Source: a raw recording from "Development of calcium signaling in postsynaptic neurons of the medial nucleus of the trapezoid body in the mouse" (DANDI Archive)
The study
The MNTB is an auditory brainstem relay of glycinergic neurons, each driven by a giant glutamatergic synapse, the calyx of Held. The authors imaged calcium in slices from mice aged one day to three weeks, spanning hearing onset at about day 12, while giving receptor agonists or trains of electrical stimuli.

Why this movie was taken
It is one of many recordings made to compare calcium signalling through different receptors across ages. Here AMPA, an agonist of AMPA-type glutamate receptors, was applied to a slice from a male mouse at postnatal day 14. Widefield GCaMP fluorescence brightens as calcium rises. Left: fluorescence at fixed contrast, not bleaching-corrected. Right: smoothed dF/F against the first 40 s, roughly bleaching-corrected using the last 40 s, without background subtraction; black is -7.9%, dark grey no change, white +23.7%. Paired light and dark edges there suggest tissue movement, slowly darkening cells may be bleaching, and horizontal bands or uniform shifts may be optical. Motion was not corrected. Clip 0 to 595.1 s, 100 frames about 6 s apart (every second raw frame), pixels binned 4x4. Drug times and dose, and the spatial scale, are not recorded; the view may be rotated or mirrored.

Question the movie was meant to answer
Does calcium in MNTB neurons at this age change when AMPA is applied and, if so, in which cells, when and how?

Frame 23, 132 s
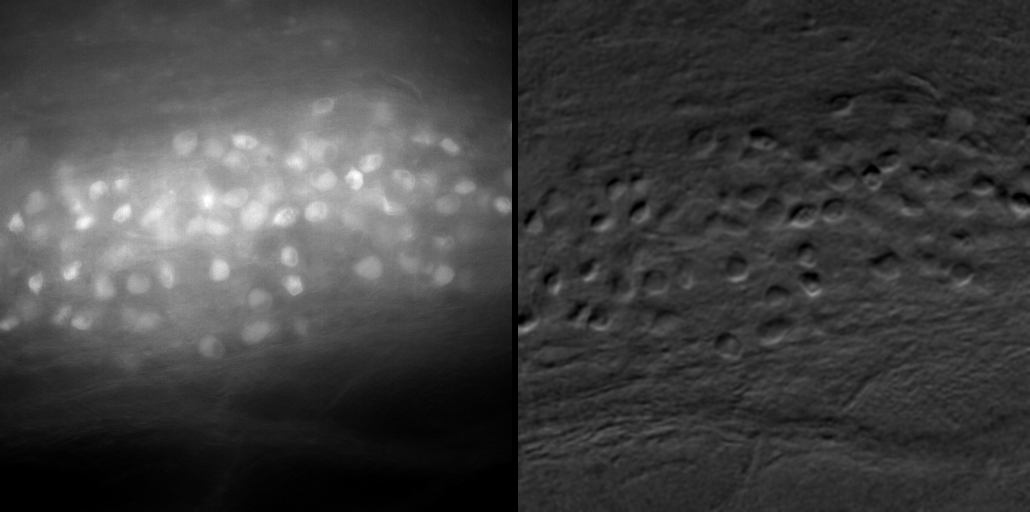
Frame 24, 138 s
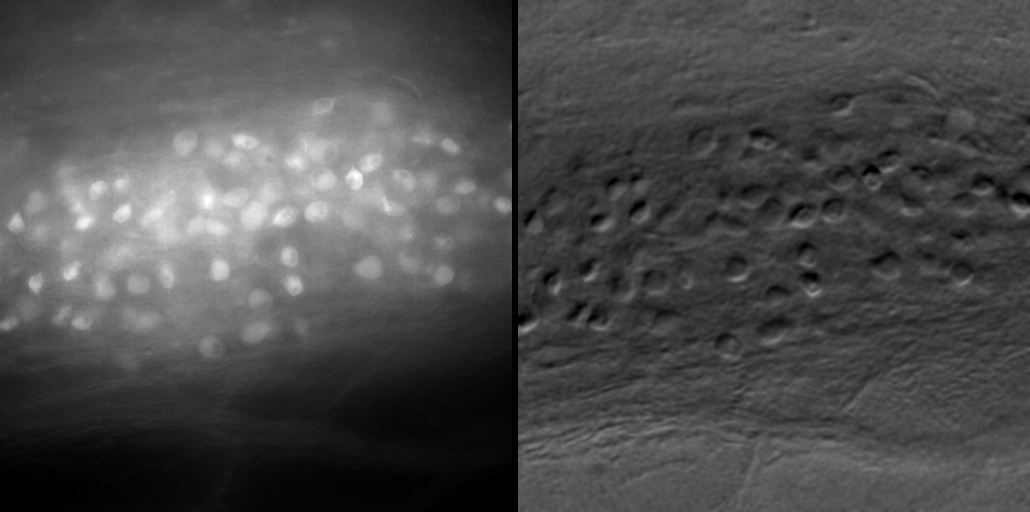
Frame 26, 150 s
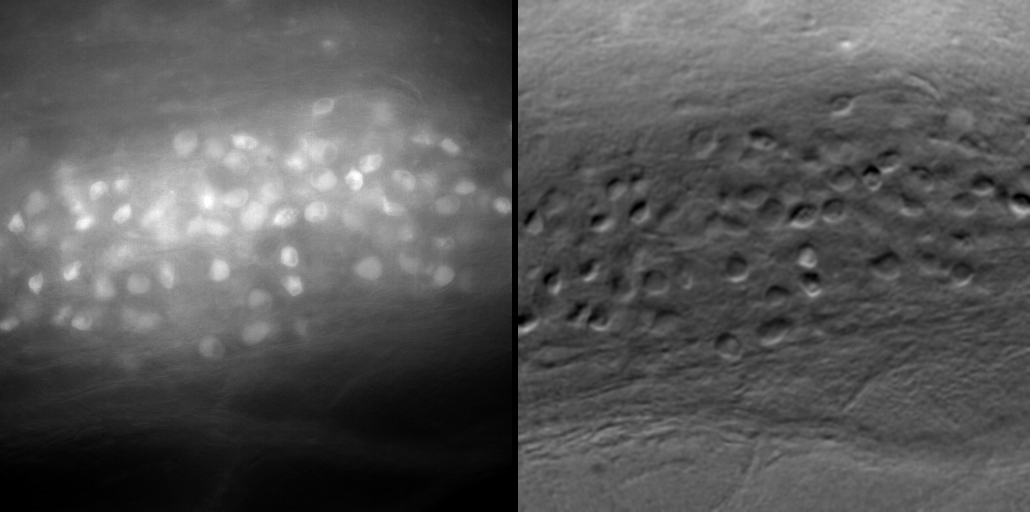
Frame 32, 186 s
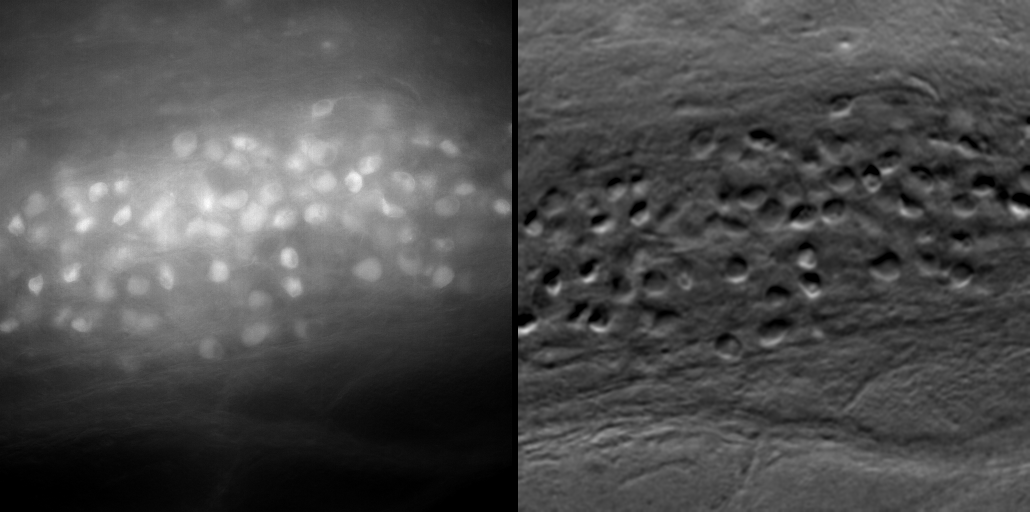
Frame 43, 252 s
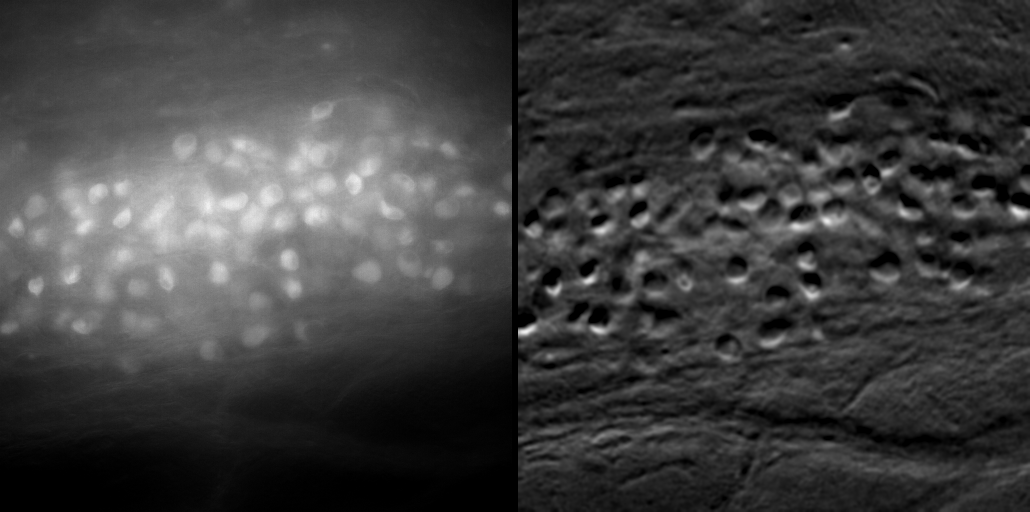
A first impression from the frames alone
One principal neuron rises far above its adjacent partner and recovers over more than a minute. This soma fills at about 150 s as the shared rise begins, while its touching partner shows mainly movement edges and the weak shared change. Its excess outlasts the shared rise and about a third remains at 252 s. The two cells should see nearly the same drug, light and drift, so a cell-specific cause is likely: receptor make-up, calcium-channel load, Kv1 current, buffering or health (inference).

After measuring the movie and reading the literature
One neuron brightens as its close neighbour stays flat
In one mouse brainstem slice given AMPA, one of 64 tracked cells suddenly brightened while its close neighbour stayed almost flat, and five other cells that were checked by eye appeared to brighten separately one to three minutes later.

Nothing in these files can test whether AMPA caused what follows: drug times are not stored, and there is no blocker, repeat pulse or viability marker. What can be tested is whether one cell truly rose alone.

It did. One of 64 tracked somata in this P14 nucleus goes from 0.960 to 1.053 of baseline between 138 and 156 s, while its close neighbour goes from 0.953 to 0.972. Against its surroundings the rise is 37% of the soma's contrast; the median of all somata is 1.7%. The difference image is a filled soma, the step is nearly the same in small and large apertures, and edge sharpness is unchanged, so movement and focus do not explain it. The flank brightens within one or two frames, which suits drug arrival. A compact spot outside the nucleus rose even more in relative terms.

Parts of the first reading fail. The cells do not touch. About half to three quarters of the excess remains at 252 s, not a third. Later recovery cannot be judged, because the field drifts and blurs.

The cell may also not be exceptional. Five later candidates were inspected and all five rise, near 205 s and between about 300 and 325 s. This is weaker evidence: the focus tests were not repeated on them, they fall in the drifting part of the movie, and the automated scan found 10 falls beside 13 rises in 72 regions. In one other movie of five, an AMPA recording at P7, three of three tracked somata rise at different times; one leads its neighbour by about 60-70 s. That movie also contains a large optical disturbance to one side, and the leading cell shows a second bump when its neighbour rises, probably stray light (inference). In three other movies rises look more clustered, but the detector is not specific enough to compare spreads.

A cell-specific cause is supported for the one soma. Which cause is untested: receptor make-up, calcium channels, potassium current, buffering and health all remain open. Single-cell calcium loading in stressed tissue is a serious rival. Spontaneous activity is not excluded; one region in another AMPA movie has a bump before the shared rise.

The source paper averages selected cells and says percent responses barely vary; its individual traces could not be viewed. The nearest opened paper reports non-simultaneous responses to bath agonists in hippocampus. What is left as new is the MNTB setting alone, so interest is modest. A repeated AMPA pulse with a viability dye and receptor blockers would decide it.

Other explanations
- Focus shift of this soma at 150 s. For: slow focus drift in the movie. Against: aperture-independent step, unchanged sharpness, flat partner. 0.04. For the five late cells the same rival was not tested: 0.25 that focus or motion explains most of them.
- Motion edge. Against: filled, registered difference. 0.01.
- Spontaneous event unrelated to AMPA. For: drug time unknown; late events are scattered; in rec_16244110 one ROI trace has a brief bump near 100 s, before the shared rise. Against: onset matches the flank within about 6 s, and among the largest steps per cell from frame 9 onward none was earlier than frame 25. 0.2.
- Injury or excitotoxic loading in single cells. For: abrupt, staggered, weak slice, drift. Against: signal starts to fall within about 20 s and outlines persist. No viability marker. 0.3 as the cause of staggering.
- Uneven drug delivery. For: the flank rises strongly and the nucleus weakly. Against: the near partner stays flat throughout; neighbours in rec_16244297 differ by about 60-70 s. 0.1 as sole cause.
- Different GlyT2 cell type, or GluA2-lacking receptors. Untested. 0.2.

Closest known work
- PMC12839610 (opened at keyword passages), the nearest: hippocampal culture and slice neurons respond non-simultaneously to KCl, domoic acid and glutamate; early GABAergic cells carry calcium-permeable kainate/AMPA receptors, others are delayed (80 s in one slice case). Same: staggered onset under bath agonist. Differs: tissue, agonist, mixed cell classes, mechanism tested. Left as new: only the MNTB setting among GlyT2-labelled cells, without a mechanism.
- PMC13679670 (opened; source): same preparation and drug; population means, cells described as uniform.
- PMC3490774 (opened at keyword passages): glutamate-evoked, mostly AMPA-receptor-mediated calcium in dorsal horn slices; brief pulses; no staggering in the passages returned.
- PMC9313431, PMC6769071 (not opened, abstracts only): delayed calcium deregulation under toxic glutamate; bears on the injury rival.

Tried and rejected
- Focus, motion and baseline saturation for the index soma.
- 'A third remains'.
- Automated counts: rises/falls were 13/10 of 72 ROIs (main), 47/52 of 74 (rec_16244286), 9/18 of 24 (rec_16244110), 49/48 of 97 (rec_16244259), 50/32 of 95 (rec_16244297). Falls include decay after peaks as well as drift, so the detector is not specific and neither the counts nor the onset spreads are used as evidence. An earlier scan listed 14 events in the main movie; five late ones were inspected.
- Cross-movie outlier scores, weak where drift was large.
- Literature searches gave nothing closer.
- Projection and excerpting: every second raw frame was kept, so onset is known only to about 6 s; 4x4 binning and sampling cannot create a rise lasting many frames in one soma. Widefield overlap could add light from another depth, but the edges stayed equally sharp. I used the left panel, so the right panel's bleaching correction cannot be the cause. Decoding the 8-bit contrast used an assumed exponent of 1.2, supported by mean changes but with pixel slopes of 0.76-0.94, so percentages are approximate.

